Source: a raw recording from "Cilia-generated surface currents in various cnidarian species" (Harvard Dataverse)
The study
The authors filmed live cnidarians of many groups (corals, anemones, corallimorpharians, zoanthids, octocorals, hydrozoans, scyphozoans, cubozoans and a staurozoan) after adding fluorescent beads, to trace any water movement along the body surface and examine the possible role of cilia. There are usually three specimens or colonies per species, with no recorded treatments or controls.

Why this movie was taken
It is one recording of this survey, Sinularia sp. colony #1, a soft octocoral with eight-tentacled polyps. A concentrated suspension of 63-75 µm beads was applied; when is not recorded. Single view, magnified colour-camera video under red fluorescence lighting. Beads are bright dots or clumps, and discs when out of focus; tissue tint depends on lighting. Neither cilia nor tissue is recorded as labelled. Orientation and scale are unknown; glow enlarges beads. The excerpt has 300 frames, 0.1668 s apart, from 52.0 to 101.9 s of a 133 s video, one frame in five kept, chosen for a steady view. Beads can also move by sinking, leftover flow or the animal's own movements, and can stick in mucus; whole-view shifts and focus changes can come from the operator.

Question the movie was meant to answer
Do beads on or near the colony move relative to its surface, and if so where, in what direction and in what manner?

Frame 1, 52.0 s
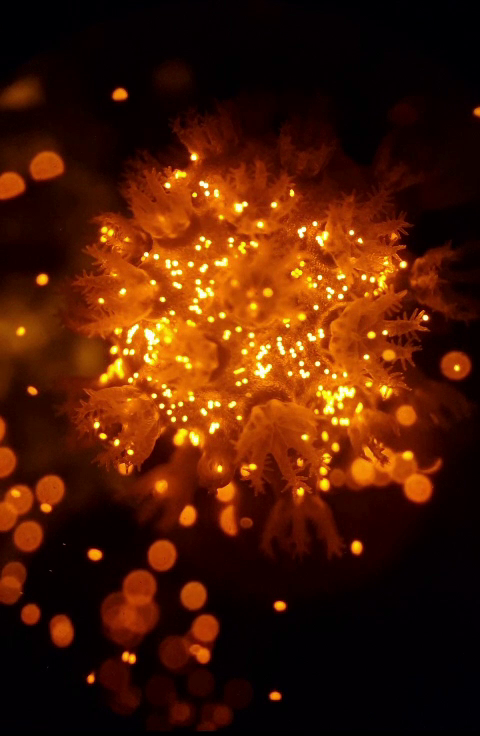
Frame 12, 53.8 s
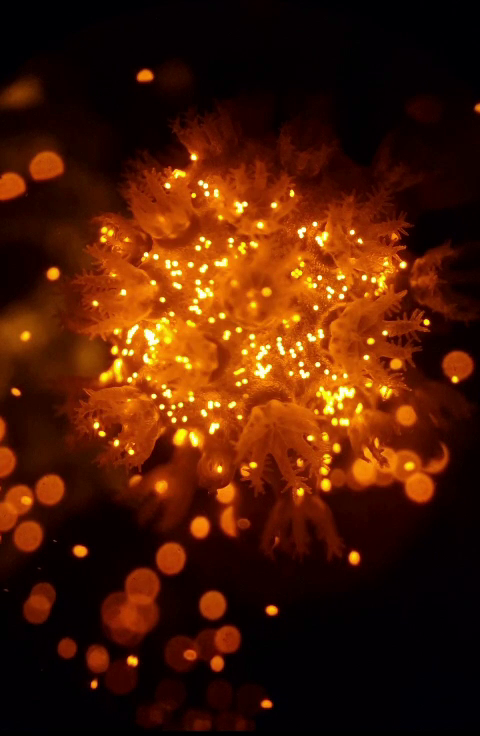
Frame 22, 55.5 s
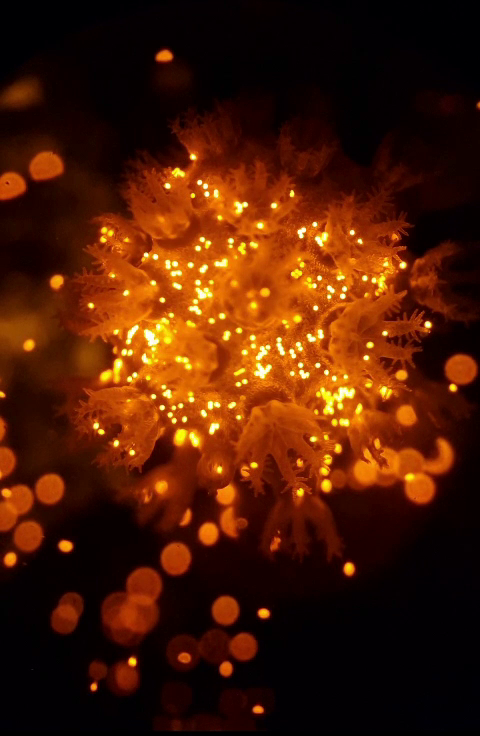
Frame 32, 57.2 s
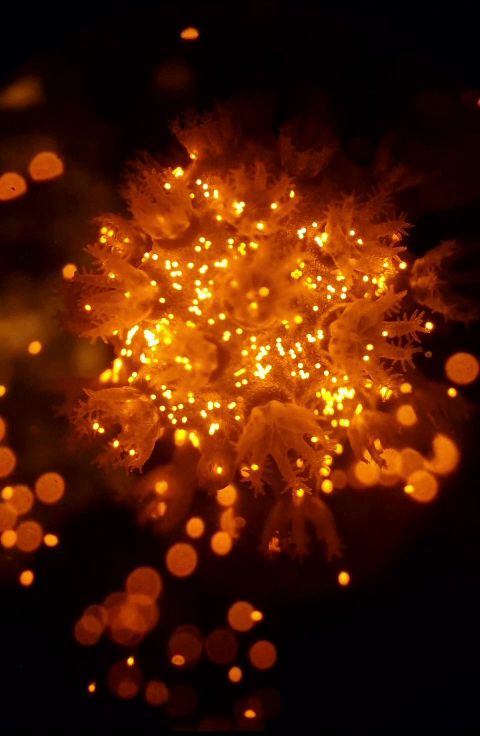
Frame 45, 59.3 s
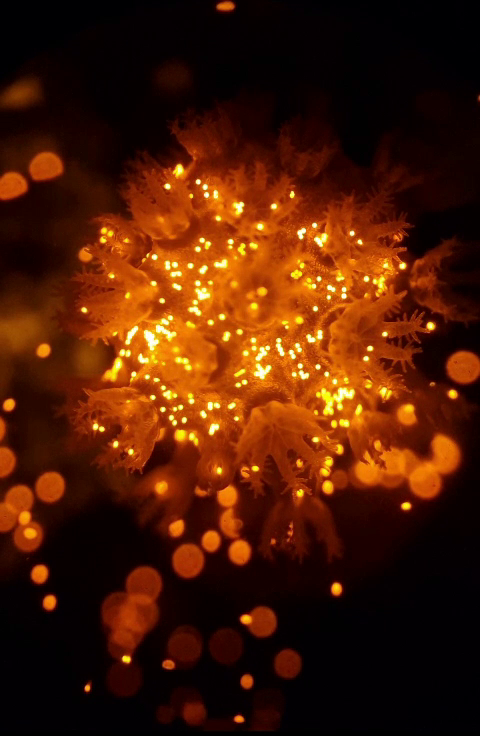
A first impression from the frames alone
Single beads make a full U-turn: in on one layer, out on the opposite one, while moving steadily through depth. Seen: at least four sharp beads move down and left past the lower right side, slow, stop sideways and then leave to the right as growing blurred discs. One turns near 68 s, one near 78 s and one near 82 s. The last descends in the view at first and ends by climbing on the outgoing leg. A slower bead farther left turns from about 76-80 s. At the far lower left a bead that had drifted left turns right and up from about 73 s. The notes treat the opposed layers mainly as separate populations, but the same particles pass from one to the other. Inference: this is a connected exchange or overturning flow with velocity reversing over depth, sampled by beads that sink or are carried downward. Whether the animal drives it or the vessel does (for example convection) is open.

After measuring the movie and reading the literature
Beads turn back while changing depth
Beside one soft coral, a few tracer beads really swing from drifting left to drifting right as their depth changes, most likely because they sink through water moving different ways at different depths; nothing ties this motion to the coral.

What is missing comes first: there is no vessel without an animal, no arrested-cilia colony and no signed depth, and none of the turning beads was followed to the floor. The cause of the flow is therefore untested.

The turns themselves are real. Of 40 moving tracks in this movie, 7 change direction by more than 100 degrees; in 4 of the 7 the disc grows across the turn. Bead A is followed in every one of 177 frames and turns at 67.0 s; B turns at 78.2 s; C at 81.2 s after a short, inferred join; F at 74.0 s; a slow bead, D, at 74-76 s. The other 3 flagged tracks do not show growth between the compared times.

In the lower right, velocity goes with depth rather than place. Position explains 17% of the variance in sideways speed, position with time 50%, position with disc size 86% (17 tracks). Opposed neighbours coexist in 161 frames, and the right-mover is the larger disc in 29 of 30 pairs, which share beads. The trend is not strictly monotonic above 22 px.

Sinking is the most likely way through the layers. Large discs lie behind tentacles, and at least one slows and stays. The source's Methods give beads denser than seawater, sinking below 1 cm/min in 1-2 cm of water. Disc growth in 15 of 15 tracks is partly built in by selection, with rates varying tenfold. Against it, several right-moving discs shrink, by edge clipping, overlap or upward motion, and one dim bead in front of a polyp turns the other way. So velocity reversal over depth is supported for this movie; connected overturning is neither shown nor needed.

The shape is partly a product of projection: a path descending along the viewing axis appears as a flat U, with depth inferred from blur. Keeping one frame in five did not create it, as steps are at most about 4 px, and no averaging enters the frame-by-frame views. The excerpt hides when beads were added and whether the flow later stopped.

Colony 2 shows two similar turns with shrinking discs; colony 3 gave none that I could verify. The nearest paper opened, PMC13111671, is the source: it reports no surface currents and no surface cilia in Sinularia and does not describe these turns in the parts read. What remains as new is a caution: in flat recordings a turning track can be a tracer changing layers.

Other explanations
1. Different beads swapped during overlaps: excluded for A, very unlikely for B, unlikely for C, whose join is inferred. <2%.
2. Bend set by place only: position R2 0.17 against 0.86 with D; opposed neighbours coexist. <5% for the lower-right beads; not tested separately for far-left G and K.
3. Whole flow reversing in time: opposed beads coexist over frames 8-284. <5% as sole cause, though time adds to the fit (0.86 to 0.94) and slow change is likely.
4. True overturning, water carrying beads down or up between layers: for it, some right-moving discs shrink and growth rates vary tenfold; against it, sinking beads and a landed disc make it unnecessary. About 10%. Some return flow must exist in a closed vessel.
5. Animal-driven flow: no pulsing noticed (not measured), no surface cilia reported, flow spans the field. About 3%, with no animal-free control.
6. Camera or focus change: one clean fixed disc stays within 0.05 px and neighbouring beads move oppositely. Excluded as the cause of the turns.

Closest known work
Nearest opened: PMC13111671 (same dataset, beads and genus). Same: beads sink slowly; no surface current on Sinularia. Left as new: only the description of single free beads reversing as their blur changes, which is a tracer behaviour rather than a biological finding.
PMC7200650 (opened, passages): ciliary vortices 200-500 um across at the Porites surface, abolished when cilia are arrested; differs in being ciliated and next to tissue.
PMC13319206 (abstract only, not opened): ciliary flow in black corals.
PMC6538919 (abstract only, not opened): single-camera depth tracking through convection; method precedent.
Searches returned nothing on this bead behaviour; that sinking particles trace bent paths in sheared water is established physics, not taken from a paper opened here.

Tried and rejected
- Identity swap: rejected for A and B by tracks with steps of about 4 px or less per frame.
- Planar eddy and time reversal: rejected as sole causes.
- Same-place comparison: 16 of 18 for depth but none within 5 s, replaced by the simultaneous test.
- D as signed depth: unreliable; clipped near the edge and unsigned.
- D growth 15 of 15: weak alone, because of selection after minimum D.
- Bead H: reaches only about zero, so not counted as a turn.
- Camera check on three disc patches: unusable, beads crossing.
- Landing disc: segmented diameter jumps between 34 and 51 px from overlaps; 2 of 5 probed points never became steadily bright.
- A check stopped on an error. Seed Q failed.
- Flow decay by thirds: mixed; speeds fall in many layers of colonies 2 and 3 but not in the largest-disc class of the main movie, so leftover stirring is neither shown nor excluded.

